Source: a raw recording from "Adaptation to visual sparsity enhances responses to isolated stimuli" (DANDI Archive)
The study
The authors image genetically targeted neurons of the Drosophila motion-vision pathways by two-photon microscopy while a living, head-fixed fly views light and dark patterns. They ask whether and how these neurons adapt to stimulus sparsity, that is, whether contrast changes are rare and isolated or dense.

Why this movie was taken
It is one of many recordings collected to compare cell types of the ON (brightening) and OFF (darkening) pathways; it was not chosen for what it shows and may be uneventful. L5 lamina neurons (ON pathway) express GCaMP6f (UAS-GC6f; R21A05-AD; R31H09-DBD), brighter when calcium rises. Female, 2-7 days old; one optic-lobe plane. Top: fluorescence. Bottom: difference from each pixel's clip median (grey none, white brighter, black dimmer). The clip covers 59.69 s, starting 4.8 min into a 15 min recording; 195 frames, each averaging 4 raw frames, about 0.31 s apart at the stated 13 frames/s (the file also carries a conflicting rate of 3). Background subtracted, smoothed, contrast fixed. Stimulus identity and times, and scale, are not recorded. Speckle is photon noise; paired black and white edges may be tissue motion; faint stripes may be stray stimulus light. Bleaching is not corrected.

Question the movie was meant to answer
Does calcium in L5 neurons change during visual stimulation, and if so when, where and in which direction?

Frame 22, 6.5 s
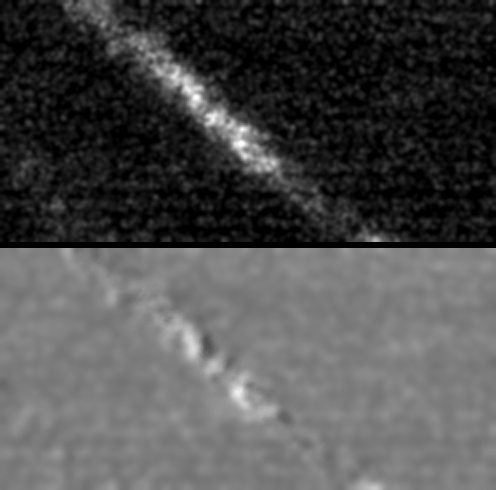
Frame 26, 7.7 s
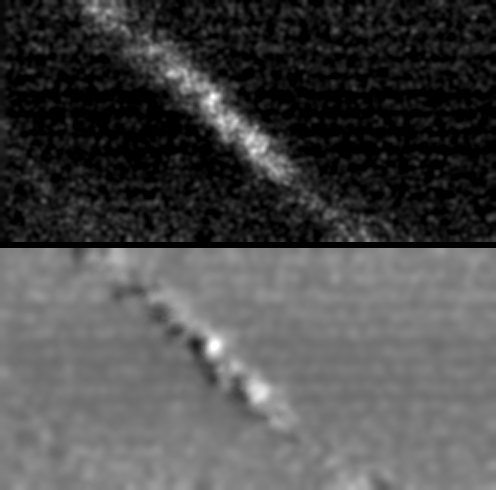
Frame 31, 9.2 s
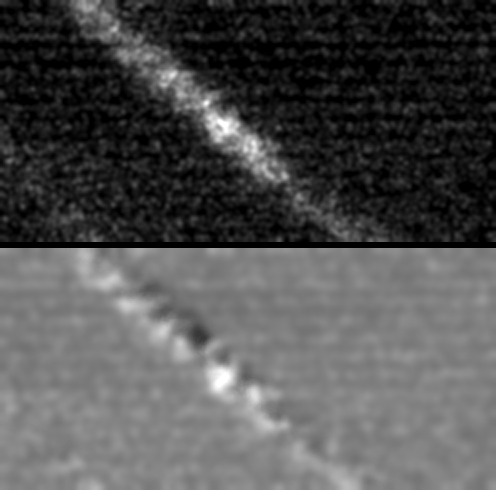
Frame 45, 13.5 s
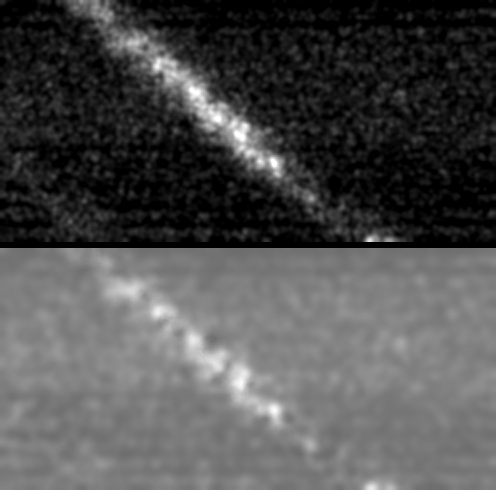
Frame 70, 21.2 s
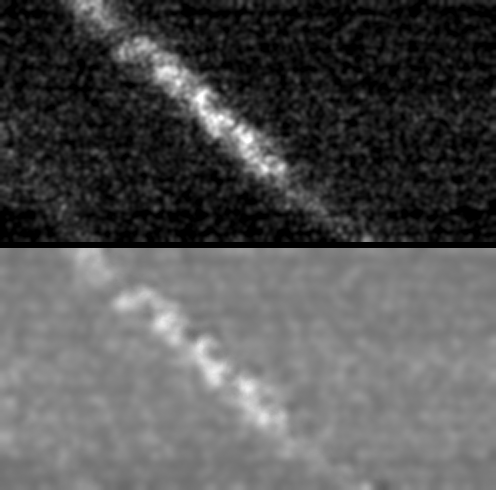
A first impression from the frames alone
L5 calcium enters a raised regime of about 30 s through a fast step, holds it without obvious sag, and leaves it through an equally fast step. Seen: calcium triples from 5.8 to 6.5 s, averages about 130% of the clip median, still peaks near 150% at 34.5-36 s, and collapses within about 0.6 s by 37.2 s, after which lows recur. Square edges and a flat plateau look more like a switch between two regimes than bleaching or slow drift. Inference: a change of stimulus epoch (for example sparse versus dense contrast, or polarity), a behavioural or neuromodulatory state, or a two-state property of the L1-L5 circuit. A plateau without visible sag would also suggest little adaptation on this timescale if the stimulus was constant, which is unknown. If the file's other frame rate is right, every duration stretches about fourfold.

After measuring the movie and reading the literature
A 30-second raised calcium block, probably the stimulus schedule
In one fly's L5 visual neurons calcium jumped up, stayed high until about half a minute after the jump and then fell within about two seconds; a second fly shows similar blocks at times that fit the same repeating 65-second programme, so the block probably follows the pattern on the screen rather than any inner switch of the cells, although the stimulus record that would prove it is missing.

What could not be tested comes first. No stimulus log, locomotion record or calcium-insensitive marker is available, so the cause of the raised block is inferred.

The block itself is there. The L5 row rises from 32% to 105% of the clip median in two frames, holds about 130% from 16 to 36.5 s, and falls to about 25% by 38 s; half-level crossings give 30.65 s. All row segments and a faint second layer step together, while band width and fine structure hardly change, so focus, motion and bleaching are poor explanations. Averaging four raw frames blurs edges by 0.3 s and cannot make a block of this length.

Two parts of the first description change. The entry is a step followed by a climb lasting several seconds, and the exit takes about two seconds. And the other regime is not a fixed low level but a series of large transients shared along the row. The absence of sag over the last 20 s is real, in one complete block.

A second L5 fly shows high, low for 33.7 s, then high again, although its own two-step fit only equals the null's 95th percentile. The two flies' lengths sum to 64.4 s and their down-steps are four 65.1 s cycles apart; alone, that has an 8% chance. Scanning periods with the main movie's timing, only 64.7-65.2 s fits the second fly well; randomised traces match in 0.2% of draws, a figure that flatters because they lack square edges. Opening events in two further flies mostly coincide to a frame. I therefore put a stimulus epoch at about 80%, for 2 of 3 L5 recordings. The same schedule fails in the other four movies, two of which are opening minutes and two of which have other recording lengths.

The kind of stimulus is less certain. The source abstract contrasts sparse with dense contrast changes. Small, less shared fluctuations on a high mean suit dense drive and isolated row-wide events suit sparse drive, but in the second fly the high blocks stay more strongly shared. Measured L5 step responses are transient (PMC12672718), which favours continuing contrast change over constant light.

The suggestion of little adaptation stays open. The slow climb did not repeat at the second fly's onset, where calcium first declined, and saturation could hide a sag. The source paper was not found, so whether it plots L5 epoch averages is unknown. What is left is a held mean in a cell with transient step responses, from one complete block.

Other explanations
1. A stimulus epoch of another kind (polarity, mean luminance, full-field against patterned), about 25%. For: the same schedule evidence. Against: flat background light, a weak cue because background was subtracted per frame; transient L5 steps. Not tested: no log.
2. Behavioural or neuromodulatory state, about 12%. For: serotonin raises calcium in L1 and L2, and L5 may carry 5-HT7 (PMC7485980); the slow climb in the main movie. Against: edges under 1 s, possible common cycle in 2 flies. Not tested: locomotion is not recorded.
3. Intrinsic two-state property of the L1-L5 loop, about 4%. For: L1 and L5 synapse reciprocally (PMC7485980); separated levels. Against: common cycle; graded transients in the low state. Not tested: needs constant stimulation.
4. Focus, motion or bleaching, under 4%. Against: unchanged width and fine structure, two layers, reversible. Not tested: no calcium-insensitive marker.
5. Indicator saturation hiding a sag, possible modifier (about 25%). For: flat top, small fluctuations. Against: L5 events reach 12 times the median in rec_16123693, a different fly and baseline.
(1 is the part of the 80% stimulus-locked total that is not dense/sparse.)

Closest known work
Nearest opened paper: PMC12672718 (passages): replots measured L5 step responses (Drews et al. 2020) as transient; a model without H-current wrongly makes L5 sustained. Same cell; it treats light steps, not 30 s epochs. Left as new: only an observed held mean in L5 for about 30 s in one complete block, under an unknown stimulus.
Source paper (abstract in the record; paper not opened): same neurons and data; no held level stated there.
PMC8967382 (passages): L1 has transient contrast and sustained luminance components; same circuit, different cell.
PMC7485980 (passages): serotonin raises L1 and L2 calcium, L5 possibly expresses 5-HT7; a drug effect.
PMC13211874 (passages): C2 and C3 synapse on L5; no L5 imaging in the passages seen.
PMC11450186 and PMC8371135 (passages): nothing on L5 regimes found.

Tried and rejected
Slow build-up as a general L5 property: present at the main onset (+0.028 +/- 0.008 per s over 6.4-16 s) but absent at the second fly's onset (-0.031 +/- 0.014 per s over 42.4-52 s; two exponentials not preferred, AIC -1.5). Its whole late block drifts up slightly (+0.012 +/- 0.007), so there is no steady sag, but the first 10 s do decline.
65 s schedule in all movies: fails in 4 of 4 others.
Background light as stimulus read-out: follows the signal in rec_16123693 and rec_16123857 (r 0.76, 0.96), so it contains tissue signal or stimulus, but is flat in the main movie (r 0.08).
Bimodality by mixture model: favoured in the main movie (BIC gain 67) but also in 4 of the 5 others, so not discriminating.
Shared transient sequence in the low epochs: r 0.09.
Two-step blocks in Tm1 and Mi1: at or below the null median.
Whole-image registration: slips along the uniform band, so only perpendicular position and width were used.

